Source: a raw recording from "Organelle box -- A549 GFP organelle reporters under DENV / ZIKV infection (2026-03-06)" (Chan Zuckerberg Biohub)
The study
Live human A549 lung adenocarcinoma cells, each well carrying one GFP-tagged organelle marker (six markers in all), were imaged in 3D on a spinning-disk confocal under Dengue virus, Zika virus or no infection (two uninfected wells).

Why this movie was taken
It is one of 9 fields of the Dengue well C5 with the ATP1B3 marker, part of a systematic collection for comparing organelles across conditions; it was not chosen for what it shows and may be uneventful. Left panel: GFP-tagged ATP1B3, a plasma membrane marker, as a maximum projection that may not span the whole cell depth (gamma 0.7, fixed contrast, brightest parts can saturate). Right panel: label-free phase of the same field, one plane. No channel reports which cells are infected. Four frames, at 0, 6, 12 and 18 h after the first; filming began a few hours after virus was added, dose not given. Scale 0.353 µm per pixel. Cells can move, divide or detach unseen between frames. No correction for bleaching, drift or focus.

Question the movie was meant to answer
Over 18 h in a Dengue-exposed well, do the distribution and brightness of the ATP1B3 signal, or the shape, number and arrangement of the cells, change, and if so how?

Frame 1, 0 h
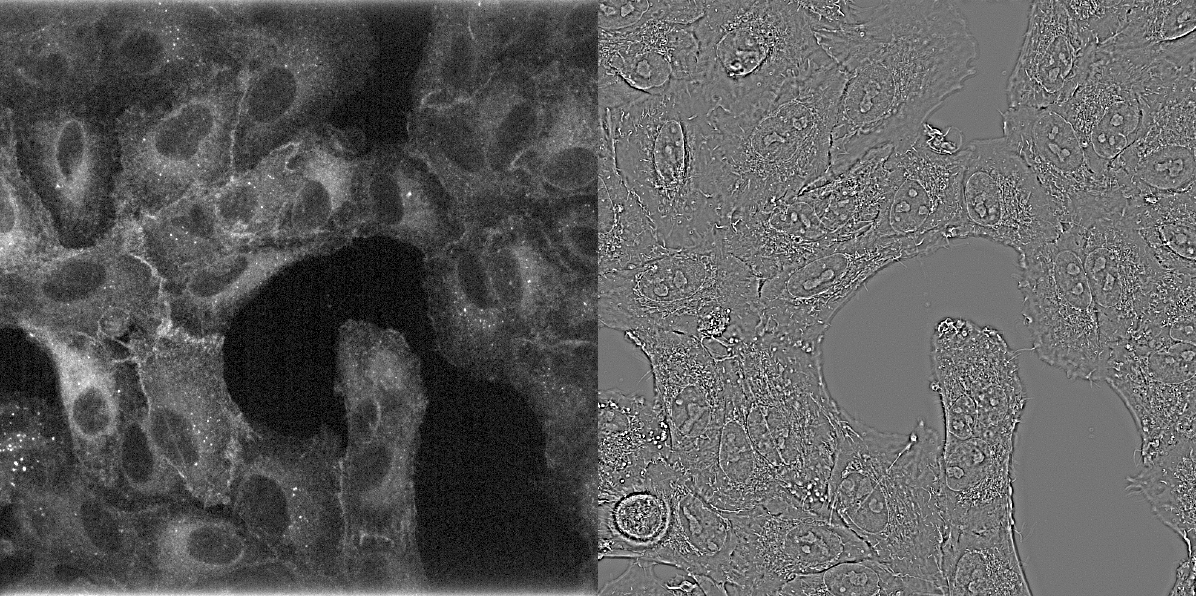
These A549 cells, a lung adenocarcinoma line, form an incomplete epithelial sheet, and the tagged protein is part of the pump that maintains their ion gradients. ATP1B3 is the β3 subunit of the Na⁺/K⁺-ATPase; from other work, β subunits help the catalytic α subunit fold, leave the ER and reach the plasma membrane. The label therefore reports both surface membrane and protein in transit. Here it covers the flattened cells as a fine haze, sharpens into lines where neighbours abut and their membranes stand side by side, and spares the nuclei. The perinuclear glow is probably ER and Golgi pools, and the puncta probably endosomes or lysosomes.

Dengue enters by endocytosis and replicates on remodelled ER, so infection could alter pump trafficking, adhesion or survival. Which cells are infected is unknown.

For now most cells look healthy: they are well spread, with intact nuclei and clear nucleoli in phase, and they border open gaps into which one narrow column of cells projects. Expression varies between cells. Two exceptions lie near the lower left: a rounded cell, either mitotic or detaching, and a granular neighbour rich in bright ATP1B3 puncta, possibly stressed. Neither can be attributed to virus.

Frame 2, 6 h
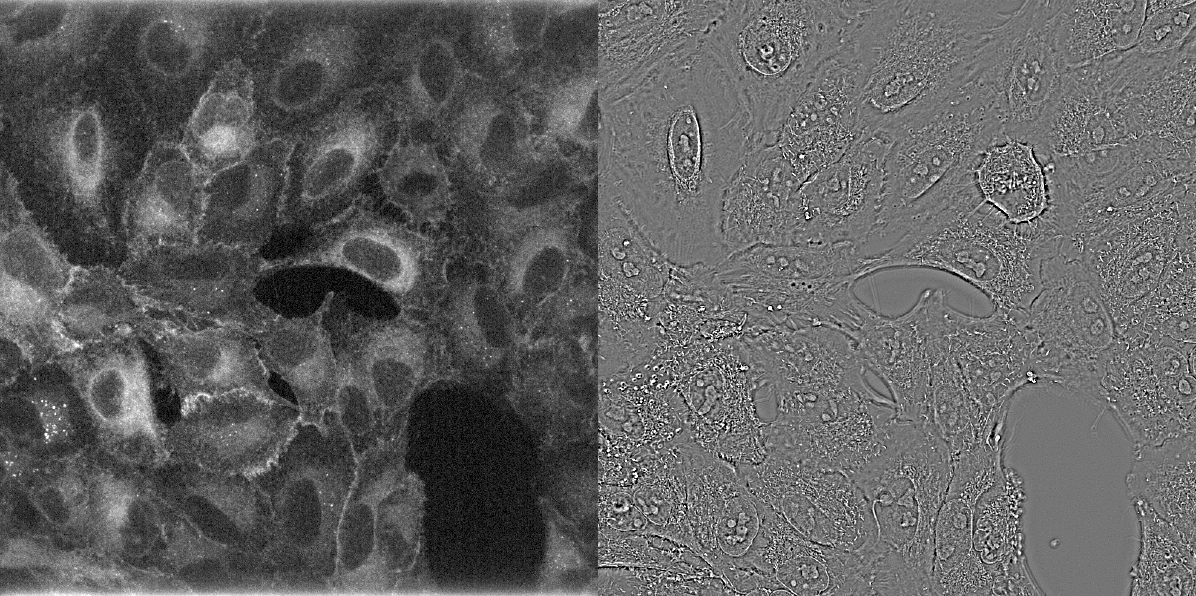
The sheet is closing its gaps, so cells in this Dengue-exposed well can still spread and make contacts: open space within the field falls from roughly 7,200 to 3,000 µm². The tip of the column that projected into open space now joins neighbours on both sides, although its lower flank still borders a reduced opening. A small lens-shaped hole remains, with a pointed protrusion reaching in, and the upper gap has closed. Migration and spreading probably did most of this, as lost contact inhibition at free edges would allow. The hole's smooth, concave upper rim suggests actomyosin tension, though actin is unlabelled.

One cell beside the hole has rounded up and is probably in metaphase: ATP1B3 still outlines it but spares a central bar about 12 µm long, where chromosomes would line up, and phase shows retraction fibres but no nuclear rim or nucleoli. The cell that was rounded at 0 h is no longer evident, its fate unknown.

ATP1B3 still marks cell borders, some now serrated where membranes probably ruffle or overlap. Several cells have a stronger perinuclear signal, as a broad ring in the one beside the hole but as a compact patch on one side of the nucleus in a few others. Either could mean more pump in the ER and Golgi, or simply thicker cytoplasm. The punctate cell persists. None of this identifies infection.

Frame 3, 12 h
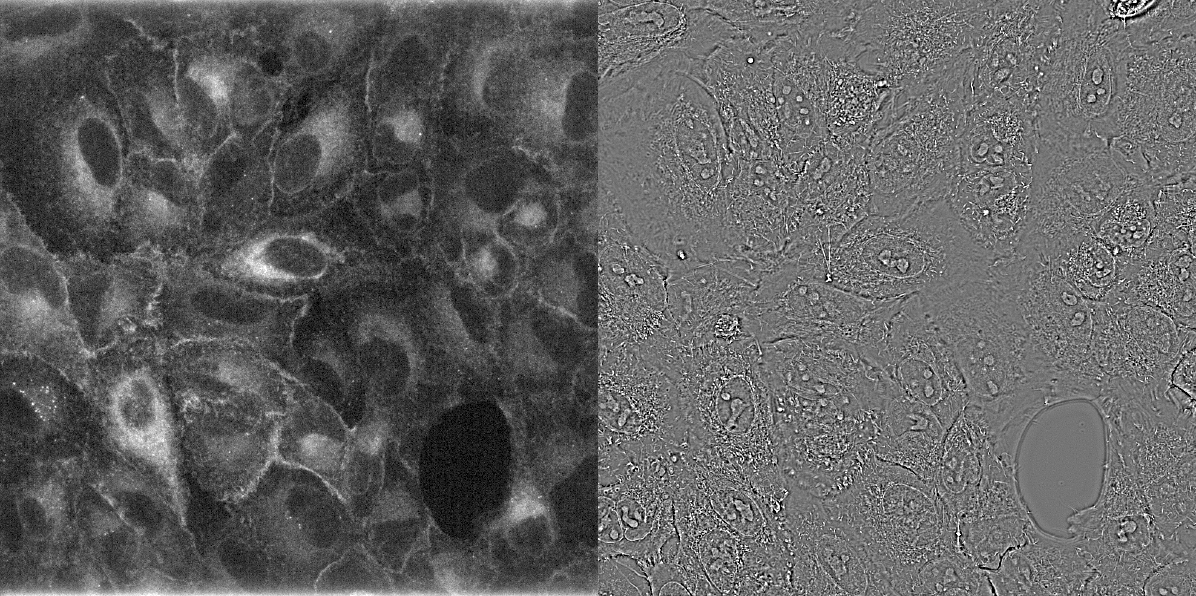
Two processes now run together: the sheet nearly completes closure, and ATP1B3 begins to gather on one side of the nucleus in many cells. The lens-shaped hole and the slits below it are covered by thin, weakly labelled cytoplasm, and the large opening has shrunk to a smooth oval of about 1,100 µm², less than half its former visible area. Spreading of the bordering cells probably did most of this, and the rounded rim again fits contractile tension. The cell with strong perinuclear ATP1B3 that bordered the hole has probably shifted over it and become spindle-shaped, its bright ring still around the nucleus.

Where the probable metaphase cell stood at 6 h, two small adjacent cells now lie, most likely its daughters, so at least one cell in this well completed division. A similar pair nearby may also be recent siblings. These small cells each hold a compact patch of ATP1B3 beside the nucleus, but so do larger, well-spread cells, so recent division alone cannot explain it. About 14 distinct patches stand out, against about 5 at 6 h. They could be pump pooled in the Golgi region, or in ER drawn together there; thicker cytoplasm could add to them.

ATP1B3 still outlines contacts, and the punctate cell persists. There is no widespread rounding or loss, so any infection here is not yet visibly cytopathic.

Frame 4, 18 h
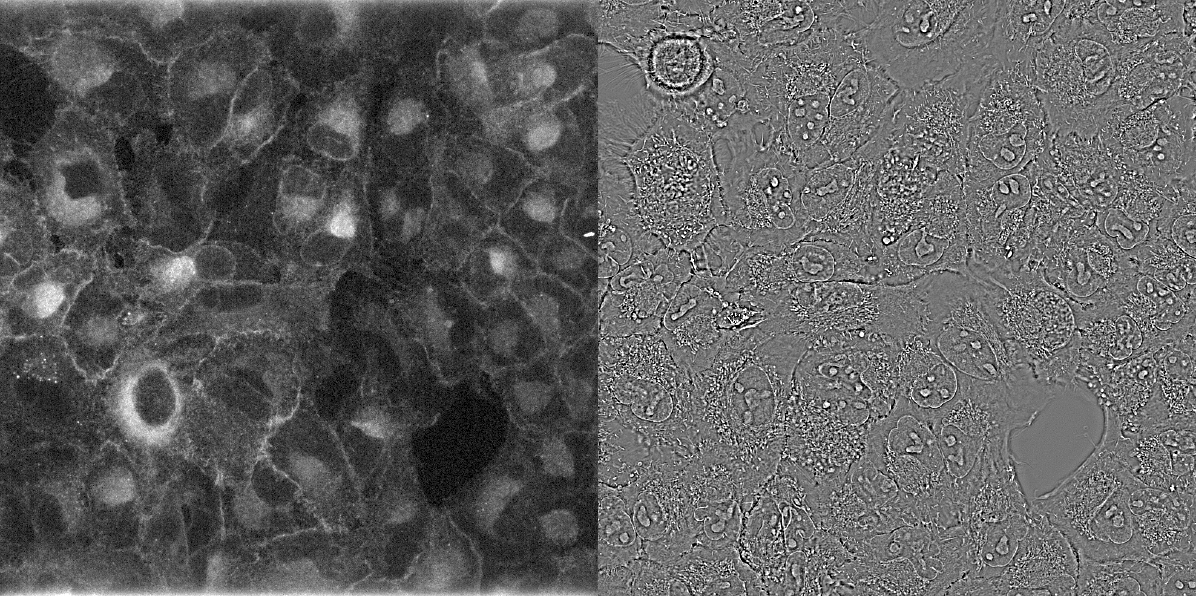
ATP1B3 has gathered beside the nucleus in still more cells, as compact patches mostly 40–100 µm² that stand out further from the rest of the cell. The cytoplasmic label overall is no brighter, and slightly dimmer, so this looks like redistribution, though bleaching is not corrected. The spindle-shaped cell over the former hole has probably turned its broad ring into one such patch, and the presumed daughters still carry label beside their nuclei. Several patches sit against flattened or notched nuclei.

In other work, Zika and some West Nile strains cluster replication membranes and ER on one side of the nucleus in A549 cells over about a day [PMC13288479], and dengue raises perinuclear ER signal over 20 h in another line [PMC9640912]. Pump subunits held in such ER could look like this. Similar patches appear in another field of this Dengue well and in a Zika well but are fewer or weaker in uninfected fields, which favours a viral contribution. Golgi pooling and crowding remain possible, and no marker shows which cells are infected.

The sheet's closure has slowed: the remaining hole is only about a sixth smaller and now angular, with a tongue of cell intruding. A large spread cell near the sheet's far edge has probably contracted, turning granular with a spiky border beside a dark gap crossed by fine fibres, probably retraction fibres. A rounded cell lies next to it but has no ATP1B3 outline of its own, so it may sit above the imaged depth, and whether it rose from this sheet is unclear. Most contacts still carry ATP1B3, without widespread cell loss.

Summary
A549 cells spread and crawl into free space until neighbours meet, while ATP1B3, the Na⁺/K⁺-ATPase β3 subunit, passes through the ER and Golgi to the surface. At 0 h the cells formed a gapped sheet, with ATP1B3 as a haze, fine contact lines and scattered puncta. By 6 h they had closed the upper gap and reduced the central one to a lens-shaped hole, and a few cells already held a compact patch of label beside the nucleus. By 12 h the lens-shaped hole was covered, the largest opening had shrunk to a smooth oval, and patches had appeared in many cells. A cell probably in metaphase at 6 h was replaced by two likely daughters at 12 h, so division continued. By 18 h closure had slowed, the cells were more crowded and still more had patches, while contacts kept their label. One spread cell had probably contracted. Patches were fewer or weaker in uninfected fields, so infection probably contributes, but crowding and normal Golgi pooling are not excluded.

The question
Largely answered for what changes, only partly for why. ATP1B3 distribution changes: distinct juxtanuclear patches rise from about 4–5 (0 and 6 h) to 14 (12 h) and 18 (18 h), not counting fainter ones, while contacts stay outlined throughout. Overall label does not rise; the typical cytoplasmic level is slightly lower at 18 h than at 12 h, so the pump marker is mainly redistributed, within the limits of an uncorrected, partial-depth projection. The sheet becomes fuller: open space falls from about 7,200 to 3,000, 1,100 and 900 µm², and nuclei counted by eye rise from about 33 to about 47. Rounding is sporadic and there is no widespread loss. At 18 h another field of the same Dengue well had 16 such patches and a Zika field 14, against 0, 2 and 9 in three uninfected fields. One of those, with as little open space as the second Dengue field, had none. This links the patches to the virus wells, but it rests on one Dengue well, one Zika well and two uninfected wells, and infected cells are unmarked.

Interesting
1. Many ATP1B3 patches at 18 h sit against flattened or notched nuclei. This could be ER gathered into a viral replication compartment, as flaviviruses do in other work, where such compartments span 50–300 µm² [PMC10754076], or a swollen Golgi region. I am confident of the association, unsure of the cause, and some uninfected cells also have notched nuclei. Test: stain for dengue NS3 or dsRNA, an ER marker and GM130, and compare uninfected wells at matched density.

2. Neighbours differ: one strongly labelled cell, probably the same throughout, keeps a broad perinuclear ring at 18 h, while another probably changes from ring to patch between 12 and 18 h. This could reflect infection status, expression level or cell-cycle stage. Moderately sure of the contrast; the cause is a guess. Test: track cells at shorter intervals, then fix and stain for viral antigen.

3. The last hole goes from a smooth oval at 12 h to an angular shape with an intruding tongue at 18 h, as closure slows. In other epithelia, cells crawl at convex edges and close concave ones by purse-string contraction [PMC12527913], so cells here may be shifting from rim contraction to crawling, though four frames make this tentative. Test: image actin and myosin, with ROCK or Rac inhibition.

